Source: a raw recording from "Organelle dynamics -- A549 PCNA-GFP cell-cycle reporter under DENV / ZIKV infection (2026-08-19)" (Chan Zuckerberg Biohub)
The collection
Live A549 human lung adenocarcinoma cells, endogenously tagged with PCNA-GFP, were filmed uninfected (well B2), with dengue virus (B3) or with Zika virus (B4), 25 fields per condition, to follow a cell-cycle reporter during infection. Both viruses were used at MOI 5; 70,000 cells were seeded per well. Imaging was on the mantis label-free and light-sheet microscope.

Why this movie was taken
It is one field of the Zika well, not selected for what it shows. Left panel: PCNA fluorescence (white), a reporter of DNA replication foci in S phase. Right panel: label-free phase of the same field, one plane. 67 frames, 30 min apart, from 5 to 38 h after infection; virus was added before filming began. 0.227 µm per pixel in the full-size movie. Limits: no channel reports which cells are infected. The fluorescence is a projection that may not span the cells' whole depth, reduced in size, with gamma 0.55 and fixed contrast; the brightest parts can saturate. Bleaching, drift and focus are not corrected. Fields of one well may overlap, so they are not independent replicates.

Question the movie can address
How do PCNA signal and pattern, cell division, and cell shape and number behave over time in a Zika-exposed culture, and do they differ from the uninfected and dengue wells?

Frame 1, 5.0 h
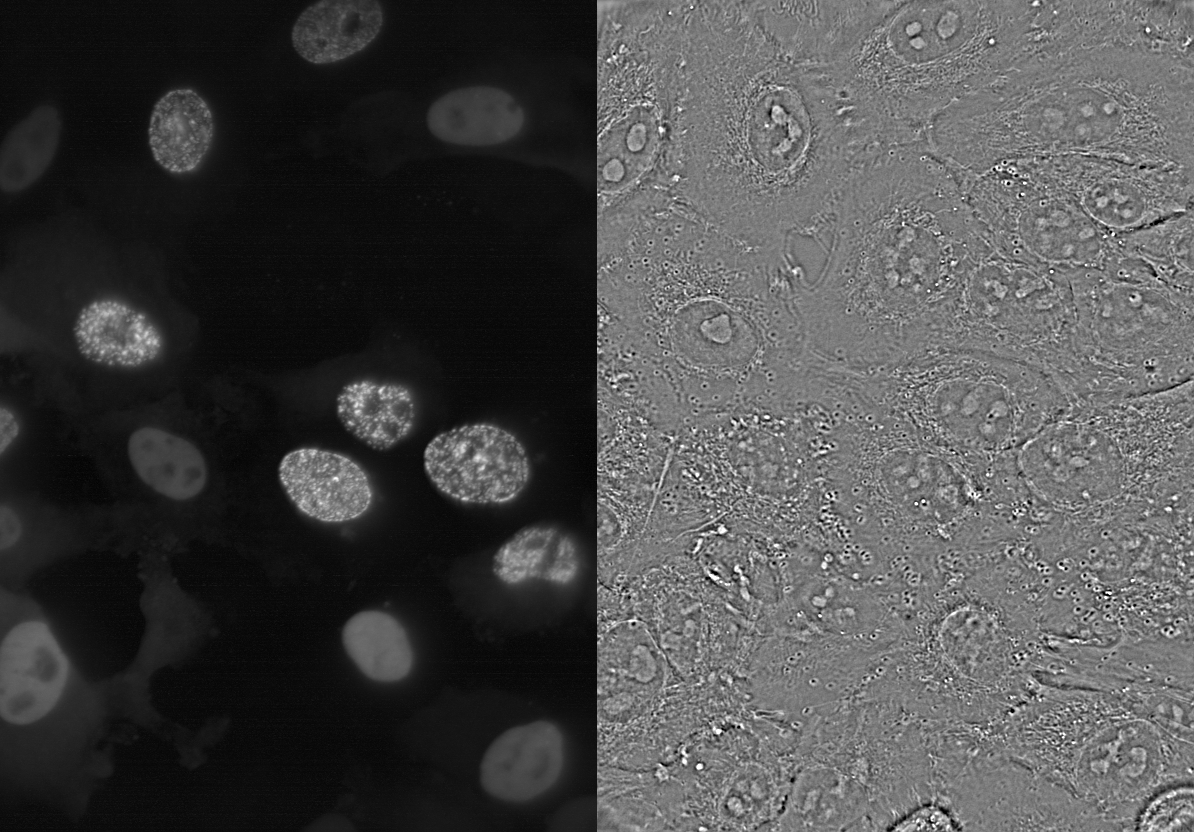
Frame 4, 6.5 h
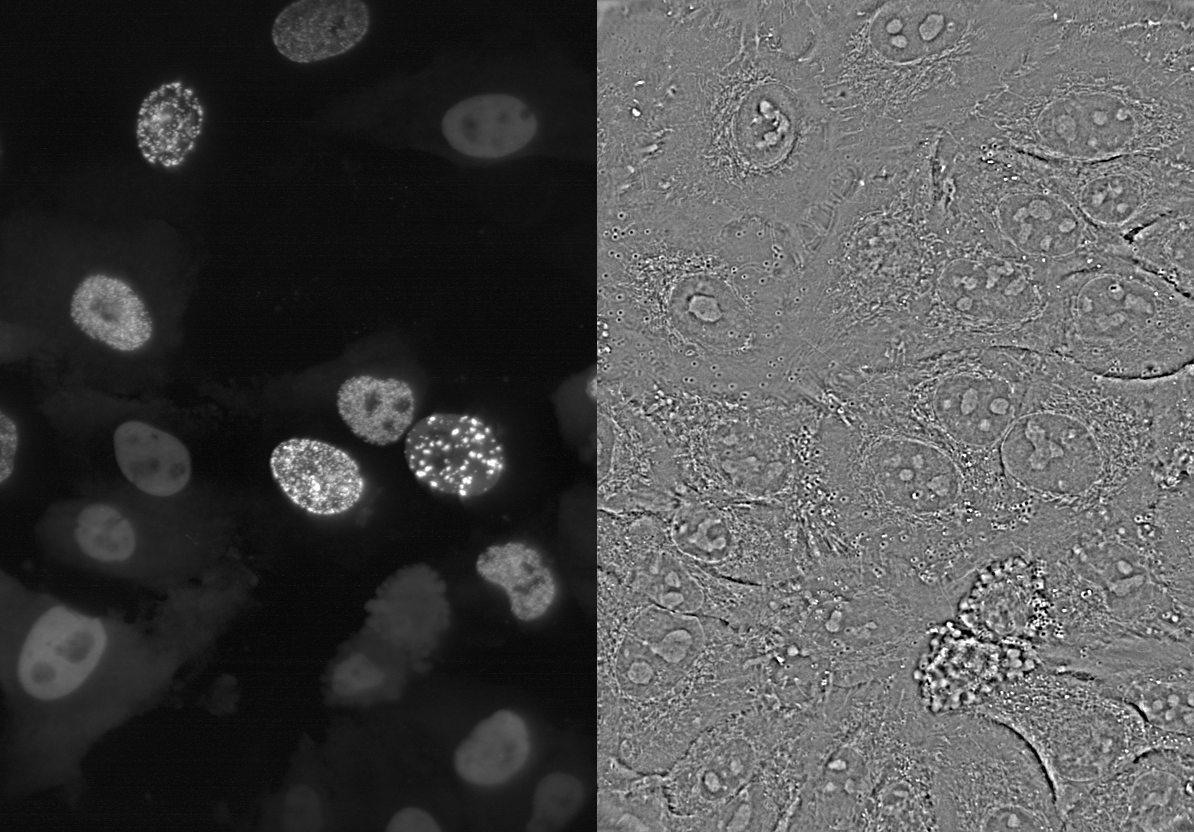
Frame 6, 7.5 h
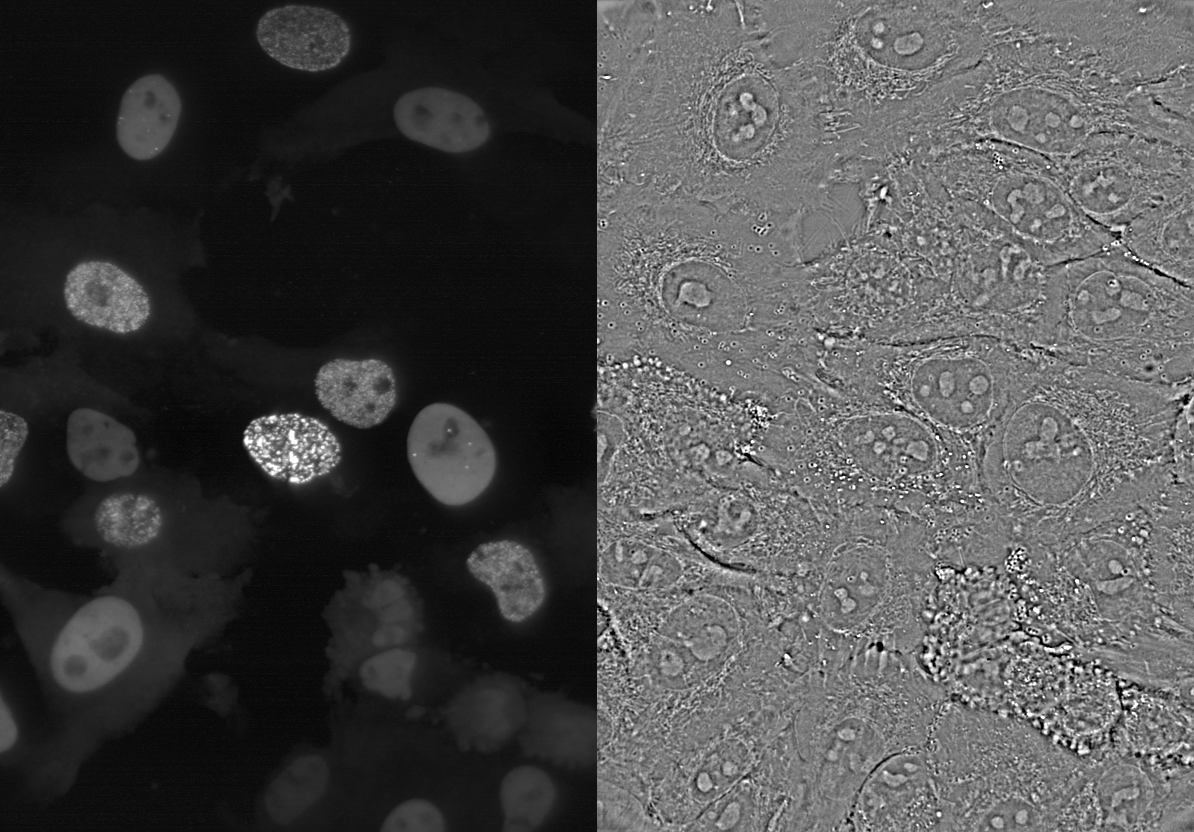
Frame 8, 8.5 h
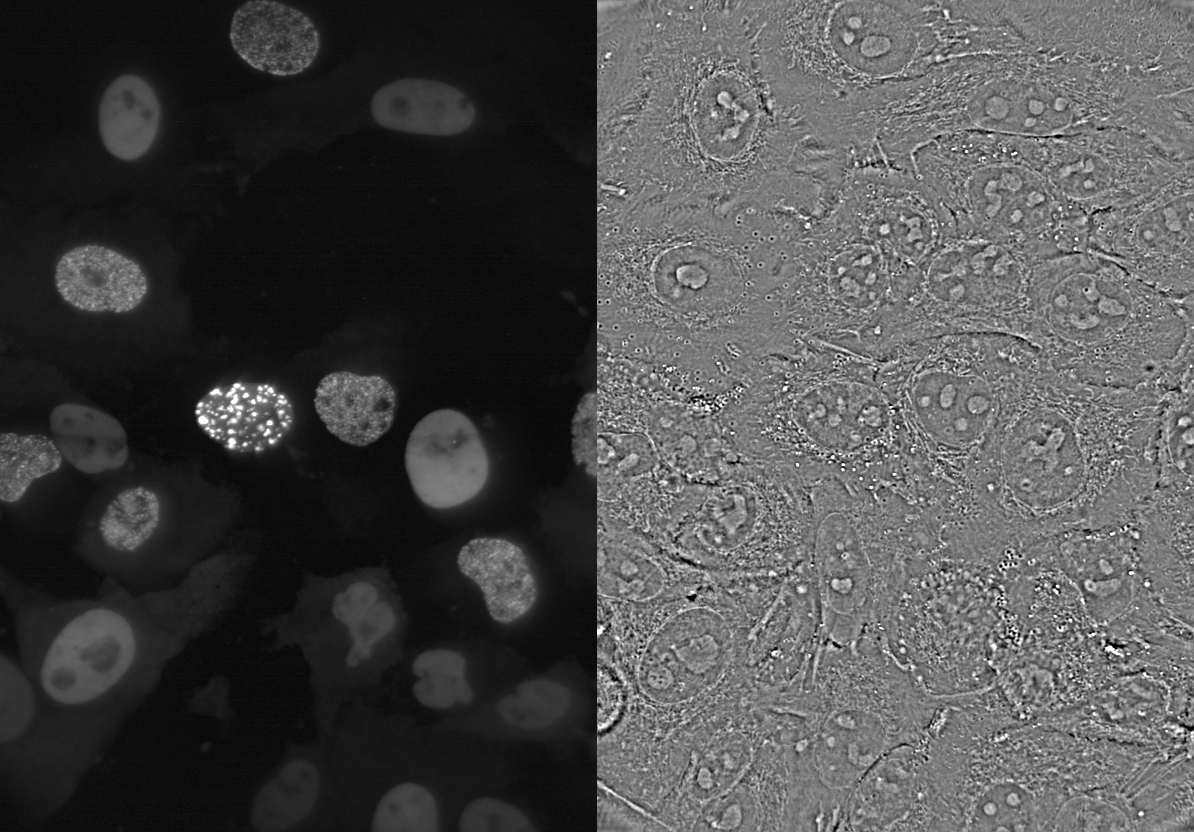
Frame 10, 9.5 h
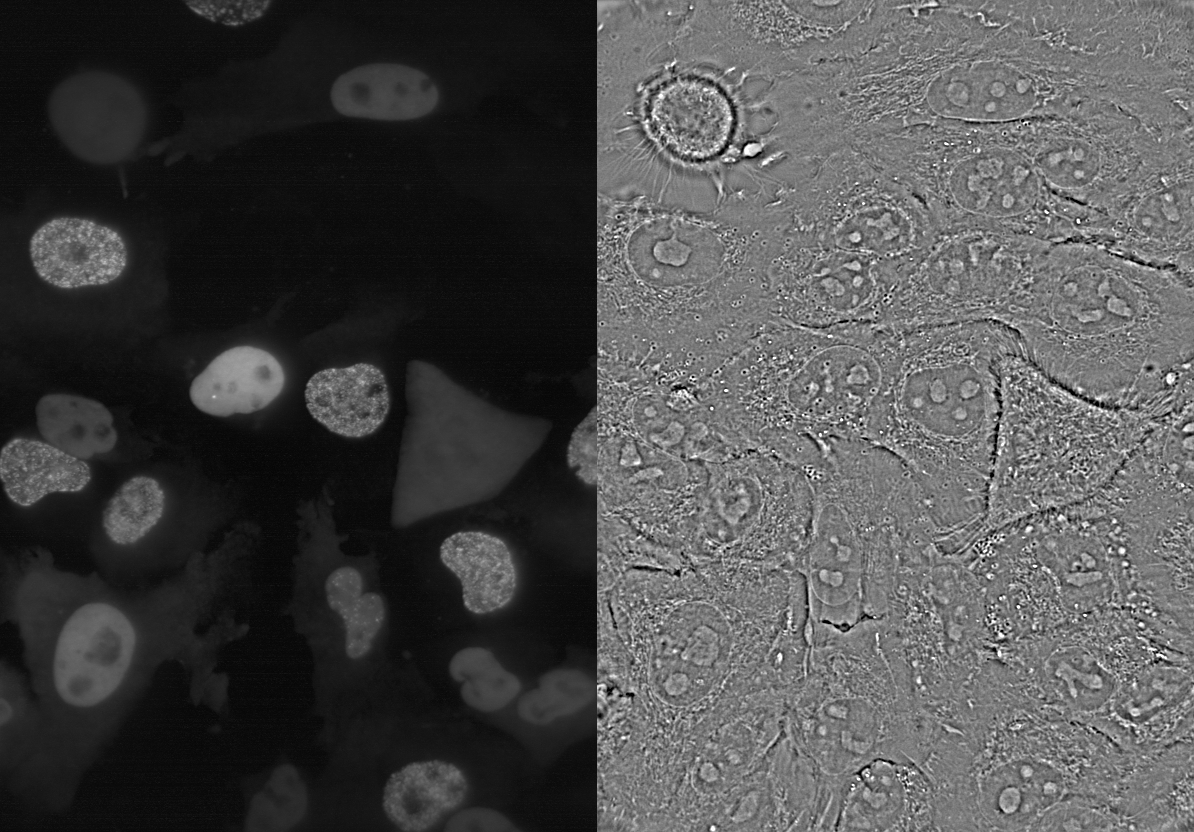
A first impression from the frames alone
S phase may open with coarse PCNA clusters that become finer before the late large foci. The textbook order is fine early foci and then coarser, later ones. Here nuclei seen entering S often look clumped first: the small left nucleus at 7.5 to 8.5 h, the lobed daughter at 10.5 h, the uppermost nucleus at 12 h and the left pair's upper nucleus at 18 to 20 h. Each becomes finer over hours, and the small left and uppermost nuclei then form well-separated late foci. Two nuclei already coarse at 5 h also become finer and reach late foci about 10 h later. The notes treat these cases one by one, as refocusing or post-mitotic compaction. The repetition suggests a genuine early clustered stage, perhaps because early-replicating domains lie close together or around nucleoli until the nucleus expands. Focus and projection could contribute.

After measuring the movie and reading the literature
Early DNA replication looks patchy, then evens out
In 24 of 27 tracked lung-cell nuclei, mostly uninfected, the replication marker PCNA looked patchy and high in contrast about an hour after replication began and more even a few hours later; 13 of the 19 followed long enough then regained contrast towards the large late spots.

Whether early replication is truly more clustered could not be settled here: there is no z-stack, DNA stain or EdU, and the one clustering test came out negative (bright-focus pair correlation 0.912 v 0.900, down in 14 of 26). What is seen is a fall in contrast after early S.

The first positive frame usually carries faint, small puncta; contrast was lower there than over the next 2 h in 32 of 32 measurable nuclei. The nucleus then becomes a high-contrast patchwork with PCNA-poor zones around nucleoli and elsewhere, evens out over about three hours, and in 13 of 19 sufficiently long tracks regains contrast towards large late foci. So S does not literally open with coarse clusters.

I tracked nuclei in six movies, linearised intensities and aligned them at S entry. From 0.5-1.5 h to 4-6 h, contrast fell in 24 of 27 nuclei and PCNA-poor area fell from 20% to 9%, in 25 of 27. Focus width fell only from 0.61 to 0.56 um and focus density did not change. Contrast peaked about 1 h after the first foci and bottomed at about 4.25 h.

Infection is not needed: contrast fell in 18 of 19 uninfected nuclei, 2 of 2 dengue and 4 of 6 Zika; the small Zika group is not significant for contrast (p=0.69), though its PCNA-poor area fell in 6 of 6. This covers one well per condition.

Projection could contribute. Nuclear edges were sharper later in 26 of 27, finest-scale variance share rose in 25 of 27, and area grew in 26 of 27, as expected if nuclei flatten or come into focus. Simple early defocus is unlikely to explain everything, because fine contrast was higher early (23 of 27), and contrast loss did not follow area growth. Non-replicating neighbours stayed flat, which speaks only to field-wide focus. The dark floor also rose in 20 of 27, so free PCNA and overlapping blur probably lower later contrast; yet absolute variation fell too, in 23 of 27. Recent mitosis is unlikely: 12 of 14 nuclei watched for at least 5 h without foci showed the fall.

My preferred explanation, untested and about 55% likely, is ordinary early replication: euchromatin first, then neighbouring and perinucleolar chromatin fills the dark zones, as domino-like models propose (PMC4829661). The record has no paper. The nearest paper, PMC11311332, already reports an initial PCNA edge-signal rise, then a plateau or decrease of about 2 h, then a mid-S rise. What remains new is modest: the dip's size and timing in these A549 fields and the accompanying PCNA-poor area. It cautions against reading high contrast alone as late S.

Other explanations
1. Free-PCNA background and optical overlap (about 25% as main cause; likely contributor). For: in uninfected cells the dark floor is 0.83 of its pre-S value early and 1.02 later; floor rises in 20/27; total PCNA rises in 23/27. Against: absolute SD falls in 23/27, and the unmasked coarse/fine ratio, insensitive to uniform background, falls in 23/27.

2. Nuclear flattening, nucleus-specific focus or projection overlap (about 15% as main cause). For: edge sharpness rises in 26/27, finest-scale variance share in 25/27, area in 26/27 (about +20%). Against: simple defocus early would lower fine contrast, but it is higher early (0.049 v 0.037, 23/27); contrast loss does not correlate with area growth (rho 0.16, p 0.41); 3/3 nuclei growing <5% still fell, a tiny group. Same-frame neighbours speak only to field-wide focus; other S nuclei are expected to rise anyway (28/34 pairs), so they are not a clean control.

3. Post-mitotic compaction (<5%). Against: 12/14 with >=5 h observed non-S before entry show the fall. For: some named nuclei had recently divided.

4. Viral effect (<3%): 18/19 uninfected show it.

5. Gamma or saturation (<3%): linearised; saturated pixels <0.05% of field in sampled frames.

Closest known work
PMC11311332 (opened, passages): nearest. Live tagged PCNA; Sobel-adjusted signal shows a steep rise, then a 'plateau or decrease lasting approximately 2 h' taken as early S, then a rise and final fall. Same kind of time course. Different: they attribute the first rise to many small foci; the passages read do not describe patches or PCNA-poor gaps. Left as new: the size and timing of the dip here, and the PCNA-poor area.

PMC4829661 (opened, passages): early foci small and evenly distributed except in nucleoli; model of stochastic euchromatic firing with domino spread and an early rise then fall in 1D cluster number. A mechanism, not this measurement.

PMC4829660 (opened, passages): early S as uniform foci, late S as bright clusters; three broad stages.

PMC5464964 (opened, passages): PCNA intensity width increases along S to a maximum at its end; no early peak reported in the passages.

PMC3447815 (opened, passages): dozens of small dots first, larger in mid S.

PMC4448323 (opened, passages): early S as small, equally distributed foci; fixed cells.

PMC10521077 (opened, passages): early replicon clusters spread and neighbours fire in sequence; sequencing in U2OS, no PCNA texture in passages read.

PMC13458202 (opened, passages): compartments at G1/S; no PCNA course in passages read.

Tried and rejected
- Pair correlation of brightest 60 foci at 1-2 um: no change (down 14/26). No planted clustered pattern was run as a positive control, so it is a weak negative.
- Focus density: no change; may be limited by resolution.
- Mean intensity in nuclear interior: no consistent change (down 15/27, p=0.9).
- First edge-sharpness measure failed (NaN); redone in a check, where it went against a purely non-optical reading (26/27 sharper later).
- Zika-only (n=6): contrast p=0.69, fine band down 3/6, coarse band down 4/6; PCNA-poor area down 6/6.
- Six of 19 long tracks lack the full dip plus late rise.
- Area growth and time observed before entry do not predict the fall (p=0.41, 0.28).
- Track 40's entry was auto-assigned to frame 14 though cv is already 0.19 at frame 10 and then 0.15; left uncorrected in all counts.
- The nucleolus-like mask changes size with time (larger early), so masked numbers are not the same area at both times; unmasked contrast also falls in 24/27.

